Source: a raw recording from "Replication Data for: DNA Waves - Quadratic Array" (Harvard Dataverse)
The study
Purified, stained DNA solutions are driven by pressure through a microfluidic channel holding a square array of fixed micropillars, and filmed. DNA length, concentration, buffer and pressure vary between recordings. There are no cells or enzymes.

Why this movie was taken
It is one condition of many, not chosen for what it shows, and may be uneventful. The sample is phage lambda DNA (48.5 kbp), 50 ng/µL in 0.13x TE, at a nominal 1500 mbar (from the file name); when pressure was switched on or off is unknown. Single-panel widefield fluorescence, 10x, mid-array (inferred). Grey is DNA-bound dye (YOYO-1 per the paper); brightness roughly follows local DNA amount and illumination. Pillars (pitch about 18 µm) and walls are dark. Single molecules are not resolved. About 1.60 µm/pixel (inferred). 225 consecutive raw frames, 21.0 ms apart (exposure 19 ms), from 27.62 to 32.33 s of a 60 s recording. Contrast is fixed within this movie, so brightness cannot be compared between movies. Flow direction is not recorded, and fluid can pass several pillars between frames, so apparent motion may mislead.

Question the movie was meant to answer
How is DNA fluorescence distributed across the pillar array under this pressure, and does that distribution change over time, and if so how?

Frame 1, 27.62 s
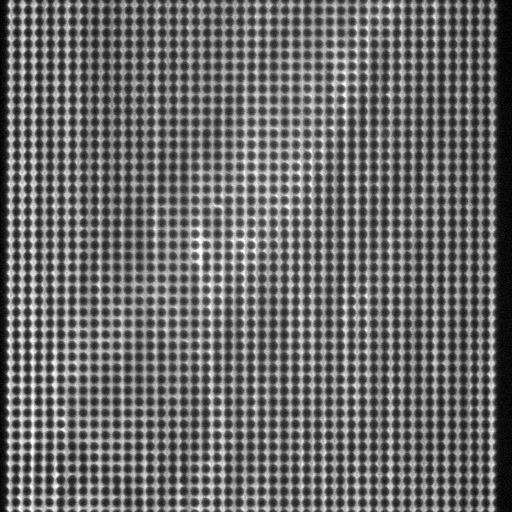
The system is a solution of lambda phage DNA pushed through a square lattice of fixed pillars, with no cells or enzymes to move it. Each molecule is a flexible coil about a micrometre across at rest, but its contour (about 16 µm, somewhat longer with bound YOYO-1) nearly matches the 18 µm pitch. At 50 ng/µL in very dilute buffer, poorly screened charges swell the coils, so neighbours probably touch or overlap. Flow squeezing through the gaps can stretch them, and their elastic recoil can act back on the flow. In other polymer solutions this stress makes flow unstable and concentration uneven; the recording asks whether DNA does so here, and how any pattern changes.

DNA already fills the array from wall to wall, but unevenly. A ragged, DNA-rich front many pillars long runs obliquely across the lattice, with locally intense patches. On one side, DNA lies mainly in continuous lanes between pillar columns, leaving the spaces within each column dim, which suggests flow along the columns, sense unknown. Within and behind the front, DNA also occupies those spaces, giving a grid, perhaps because flow turns sideways or DNA enters sheltered zones. This resembles an elastic, wave-like disturbance, but uneven loading or trapped DNA could look similar in one frame.

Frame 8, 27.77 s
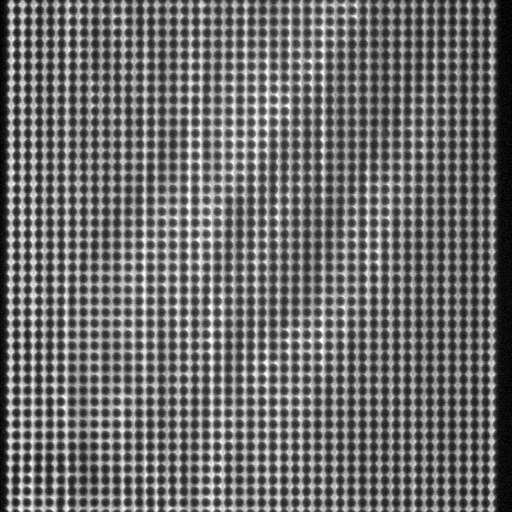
The DNA is redistributing within about 0.15 s, and it now forms two oblique DNA-rich bands instead of one dominant front. The original front keeps its slant while sliding sideways by about five pillar columns across its middle, less than one column between frames or about 0.6 mm/s, while the intense knot beside it is gone within a few tens of milliseconds. Fresh intense patches appear elsewhere along the front and are just as short-lived. From about 27.7 s a second, roughly parallel band becomes clear in the formerly lane-dominated side. Between the bands, DNA remains mostly in lanes, and the spaces within columns are dim.

This turnover weakens the idea of static loading or DNA stuck on pillars. It fits a moving disturbance in which stretched, overlapping coils probably recoil and deflect flow, drawing DNA sideways into the sheltered spaces. Uneven DNA arriving from upstream could still contribute. The bands move smoothly enough to follow from frame to frame, but because they are oblique, a sideways shift looks the same as travel along the columns, so flow sense remains unknown.

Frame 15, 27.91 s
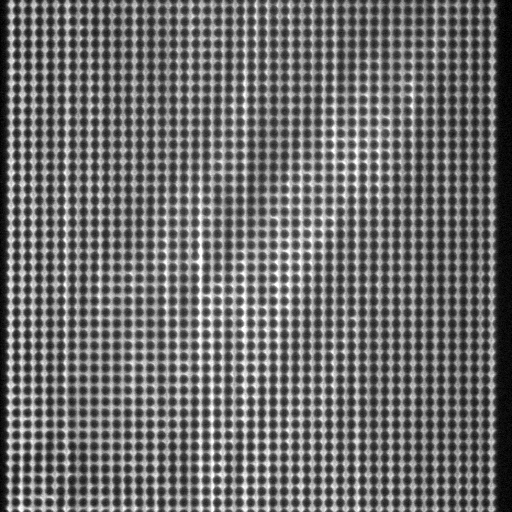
The second DNA-rich band is taking over as the first front breaks up. It keeps its slant but shifts about five pillar columns toward where the front had been, and it becomes brightest after about 27.87 s. The front now survives mainly as patchy grid and a few intense lanes, one of them continuous past nearly 30 pillars.

In the band's new position, DNA now bridges spaces within the columns that were dim. On the side the band has left, those spaces have dimmed again, leaving lanes. This filling and emptying within about 0.14 s is far too fast for diffusion of coils this long, so flow must exchange the DNA, and lasting capture on the pillars becomes less likely.

The shift matches the first front's slide in slant, sense and speed, about 0.6 mm/s sideways. That suggests successive waves, although two bands cannot show that they recur. Probably stretched, overlapping coils build elastic stress that diverts flow as each wave passes, but DNA arriving unevenly from upstream remains possible.

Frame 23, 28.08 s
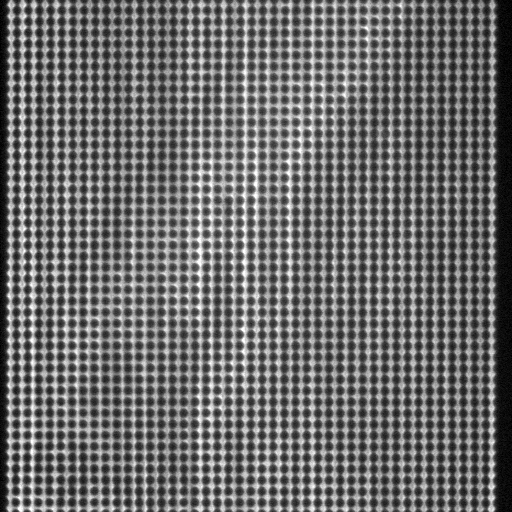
The DNA-rich band peaks, then weakens and partly frays into lanes as it keeps migrating. Around 27.98 s it is at its strongest: DNA fills the dim gap left between the two bands, joining them into one long oblique grid. By 28.08 s it is fainter, and its brightest DNA toward one end lies in a few separate lanes. Throughout, the band moves another six or seven columns the same way, about 0.7 mm/s sideways. On the side it has left, the spaces within columns dim again as DNA returns to lanes.

This advance is as gradual and as fast as the earlier ones, favouring a travelling disturbance over unrelated patches. Probably overlapping coils build up stress, divert flow and DNA sideways, then relax, letting flow straighten. No third band has followed yet. One lane keeps brightening in the same column as the band passes, perhaps a persistent DNA-rich stream or a local irregularity in the array.

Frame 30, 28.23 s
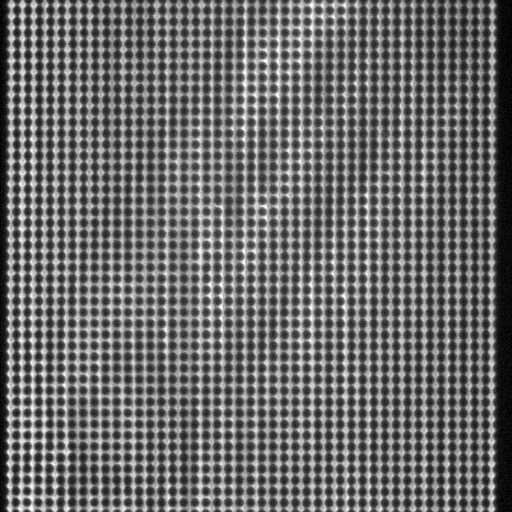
The DNA-rich band sharpens, weakens and splits while still migrating. By about 28.12 s its DNA lies in a narrower, stepped oblique front, but the band holds less excess DNA than it did near 27.98 s and keeps fading. From about 28.21 s a second, roughly parallel strand trails it across the middle of the array, with dim spaces within the columns between them. At the same time a third, still faint oblique band appears near the side wall that the earlier bands moved away from. Near one end of the field, the front's trailing edge advances about five columns the same way, roughly 0.6 mm/s sideways, and DNA behind it returns to lanes.

The steady slant and direction, despite changing bright patches, suggest a collective flow disturbance that repeatedly reorganises the DNA. Probably elastic stress in overlapping coils varies along the front, so parts of it lag and split; uneven DNA supply could look similar. The long bright lanes shorten or fade along with the band, so the passing wave feeds them, whether or not the array also favours those columns.

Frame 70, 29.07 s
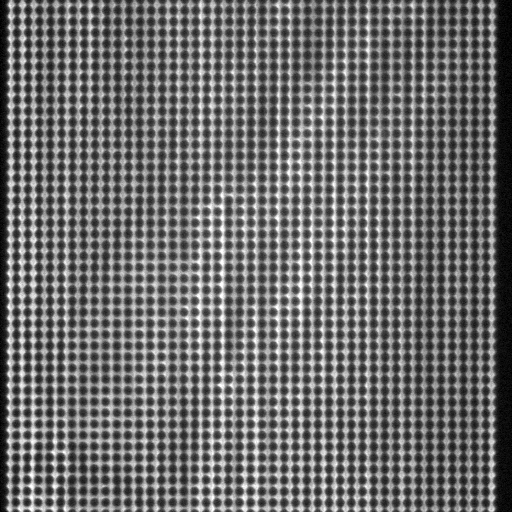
The DNA solution keeps passing through the same disturbance without clearing or clogging, so the waves recur. The array ends much as it began, with two oblique DNA-rich strands joined to a broad grid, and lanes persisting near both side walls. In between, fresh bands build up on the side the earlier ones left: one becomes intense around 28.55 s, shifts the same sideways way and breaks into long lanes by 28.69 s. A weaker one forms by 28.84 s and a further strand by 28.92 s, at irregular intervals of a few tenths of a second or less.

Around 28.92–28.99 s, DNA thins in both the lanes and the side spaces between two strands, so the waves carry real differences in local DNA amount rather than only switching DNA from lanes to grid.

Away from the bands, small DNA-rich and DNA-poor stretches run along the lanes at roughly 10–12 mm/s, all in one sense, which is probably the flow sense. The bands progress along the columns in that sense at only about a tenth of this speed. DNA therefore probably streams through each band, and a rich patch merely carried along cannot explain it. That favours a self-organised instability in which overlapping coils load and release elastic stress.

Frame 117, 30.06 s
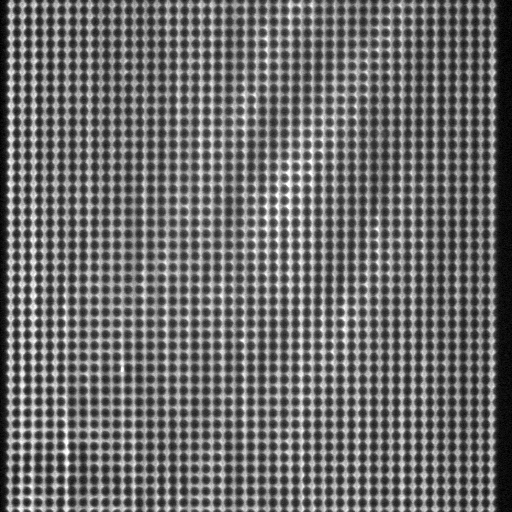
The DNA waves keep recurring, and no build-up or clearing of DNA is evident across the array. A strong band peaks near 29.15–29.2 s with weaker parallel strands on either side, and DNA is then more evenly spread by about 29.45 s. A fresh oblique strand appears toward one side wall by 29.55–29.6 s. It strengthens into a dense grid around 29.76–29.83 s, and drifts about 15 columns in roughly 0.45 s before fading, again about 0.6 mm/s sideways. A successor is visible by 29.98 s and becomes the intense central strand at 30.06 s, with a weaker strand on either side.

The strands keep their slant and direction but not their spacing or strength, which suggests an irregular flow instability. Probably stretched, overlapping coils repeatedly load and release stress as flow is diverted.

One small, intense spot lodges beside a pillar at about 29.64 s. At about 29.70 s it is gone from there and an identical spot sits three pillars further along the same lane, in the sense the lane fluctuations run, where it stays while waves pass. It is probably one DNA clump or stained particle that slipped downstream and caught again. Capture may therefore occur locally, but cannot explain the migrating bands.

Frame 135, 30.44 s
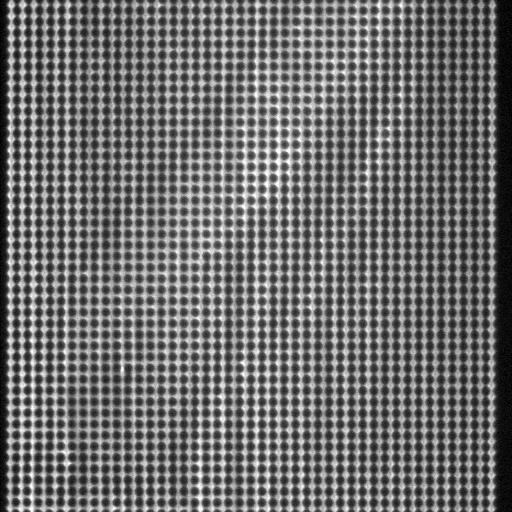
The DNA solution passes one wave on to the next, with no net change in state. The central DNA-rich strand of 30.06 s moves sideways the usual way and fades into scattered lanes by about 30.25 s. Meanwhile the weak strand behind it strengthens: by 30.19 s the two run parallel with DNA-poorer lattice between them. The follower crosses about 10 columns by 30.44 s, roughly 0.7 mm/s, and fills the side spaces to form a dense grid near where its predecessor stood. Another weak strand already trails it.

The follower reaches its predecessor's place after roughly 0.3–0.4 s, but strength varies from wave to wave. Because the follower intensifies within the field, and lags far behind the DNA streaming along the lanes, it probably gathers DNA locally as stretched coils divert flow. A richer patch merely carried from upstream would have swept through the field in under 0.1 s. DNA beside the far wall stays in lanes, perhaps because the wall blocks sideways flow. The intense spot has not moved, supporting local capture.

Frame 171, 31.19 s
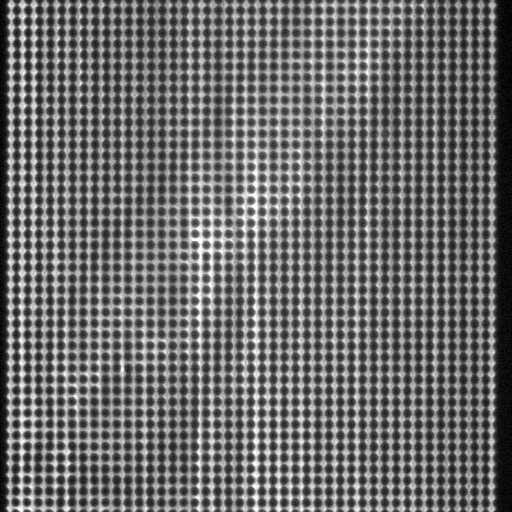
The DNA solution stays in the same wave-bearing state, ending with one strong oblique strand near where the 30.44 s strand stood and no net filling or clearing. In between, DNA is unusually evenly spread, with one broad, weak strand (about 30.69 s), and then forms two strands about 10 columns apart at 30.82 s with markedly thinner DNA between them. The follower seen at 30.94 s shifts roughly eight columns by 31.19 s as its predecessor fades, again about 0.6 mm/s sideways, so wave speed appears steadier than strength.

The new strand's DNA is concentrated in a stepped knot, with two intense lanes running from it to the upstream end of the field. These lanes occupy columns that also brightened at 30.44 s, and both lie among the few columns that have most often carried the brightest lane. Slight pillar or inlet irregularities probably bias where DNA streams, while elastic stress in overlapping coils probably drives the waves. The small caught spot is unmoved, so these waves' forces do not dislodge it.

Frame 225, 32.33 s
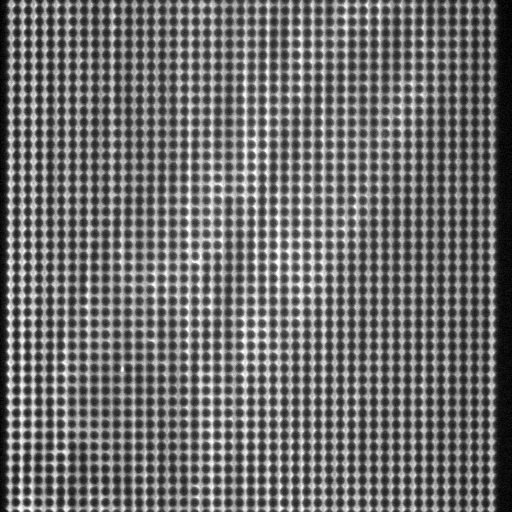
The DNA solution passes several more waves and ends in the same unsteady state, without steady flow, clearing or clogging. After the 31.19 s strand fades, DNA is most evenly spread near 31.36 s. A DNA-poor strip and a weak wave follow by about 31.5 s. A strong front at 31.72 s shifts the usual way and frays into lanes by 31.87 s. DNA is nearly even again around 31.95 s, when only a weak follower is present. That follower sharpens into a stepped front by 32.04 s, about 0.3 s after its predecessor stood there. By 32.33 s two moderate strands run parallel, about 11 columns apart. Drift remains roughly 0.6–0.8 mm/s sideways, about a tenth as fast along the columns as DNA streams through the lanes.

A weak strand strengthening within 0.1 s supports local gathering of DNA, probably as overlapping, stretched coils load and release stress. The two lanes of 31.19 s brighten again around 31.80 s. Others are brightest at moments, but the strongest upstream lane falls within the same few neighbouring columns in about four frames out of five, so some pillar or inlet bias probably persists beneath the waves. The caught spot is still in place.

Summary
Pressure drives overlapping lambda DNA coils through the pillar lattice, and the DNA sorts into moving oblique bands instead of staying evenly mixed. DNA fills the array wall to wall at 27.62 s. Outside a band it runs in lanes between pillar columns; inside, it also fills the spaces within columns, forming a grid. The first front gave way to a second band by 27.91 s, which peaked near 27.98 s and then split. Further bands formed near one wall, drifted the same way, frayed and were replaced until 32.33 s, with strong ones near 28.55, 29.2, 29.8, 30.4, 31.15 and 31.7 s and weaker ones between. The array neither cleared nor clogged.

Small DNA fluctuations ran along the lanes at roughly 10–12 mm/s in one sense, probably that of the flow. Bands drifted sideways at about 0.6–0.8 mm/s, which is only about a tenth of the lane speed when measured along the columns. DNA therefore probably passes through the bands, so they are not simply rich patches carried from upstream. Stretched coils probably load and release elastic stress, diverting flow and gathering or thinning DNA. In similar square arrays, vortices in the gaps between pillars accumulate and shed DNA as the local flow switches side (PMC10893274); single gaps are too small to show that here. Stress was not measured.

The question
The movie answers the distribution clearly and its cause only partly. DNA is everywhere between pillars but concentrated in oblique bands many pillars long, with lanes elsewhere (27.62, 30.44 s). Band crests hold more DNA and troughs less in both lanes and side spaces. The distribution changes continually: bands shift within 0.15–0.3 s (27.62 to 27.91 s) and keep recurring without net trend (29.07, 32.33 s). Strong waves cross mid-array about every 0.6 s, with weaker ones between, giving a second rhythm near 0.3 s. Bands move about a column per frame or less, so their drift is not an aliasing artefact. In the companion 2000 and 3000 mbar recordings, lane fluctuations run faster, roughly with pressure, and the main rhythm quickens to about 2.2 and 2.7 per second, against 1.6 here. With one recording per pressure and no pressure record, onset and repeatability stay open.

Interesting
First, every clear band kept the same slant and drift sense, although a square lattice has no built-in handedness. With round pillars, two mirror-image wave orientations are reported to occur equally often (PMC10603618). The companion recordings share this slant, so either one state survived between runs or slight misalignment biases it. I am confident of the pattern, unsure of the cause. Reversing flow, rotating the array and repeating runs from rest would separate these.

Second, the spaces within columns toward the upstream corner that the bands drift toward stayed DNA-filled throughout, while lanes persisted along the opposite wall, where bands first appear. The largest swings lay between, toward the downstream half. Waves may strengthen and then blur together as they cross the array, or walls may suppress sideways flow. Confidence in the map is good, in the cause moderate; wider arrays, bead tracking and faster imaging would test it.

Third, a small intense spot lodged beside a pillar at about 29.64 s, was three pillars downstream by 29.70 s and stayed there to the end. It could be DNA hooked or clumped on a pillar, or stained debris. Its persistence is clear, its identity is not. High-magnification imaging, DNase treatment afterwards and dye-only controls would identify it.

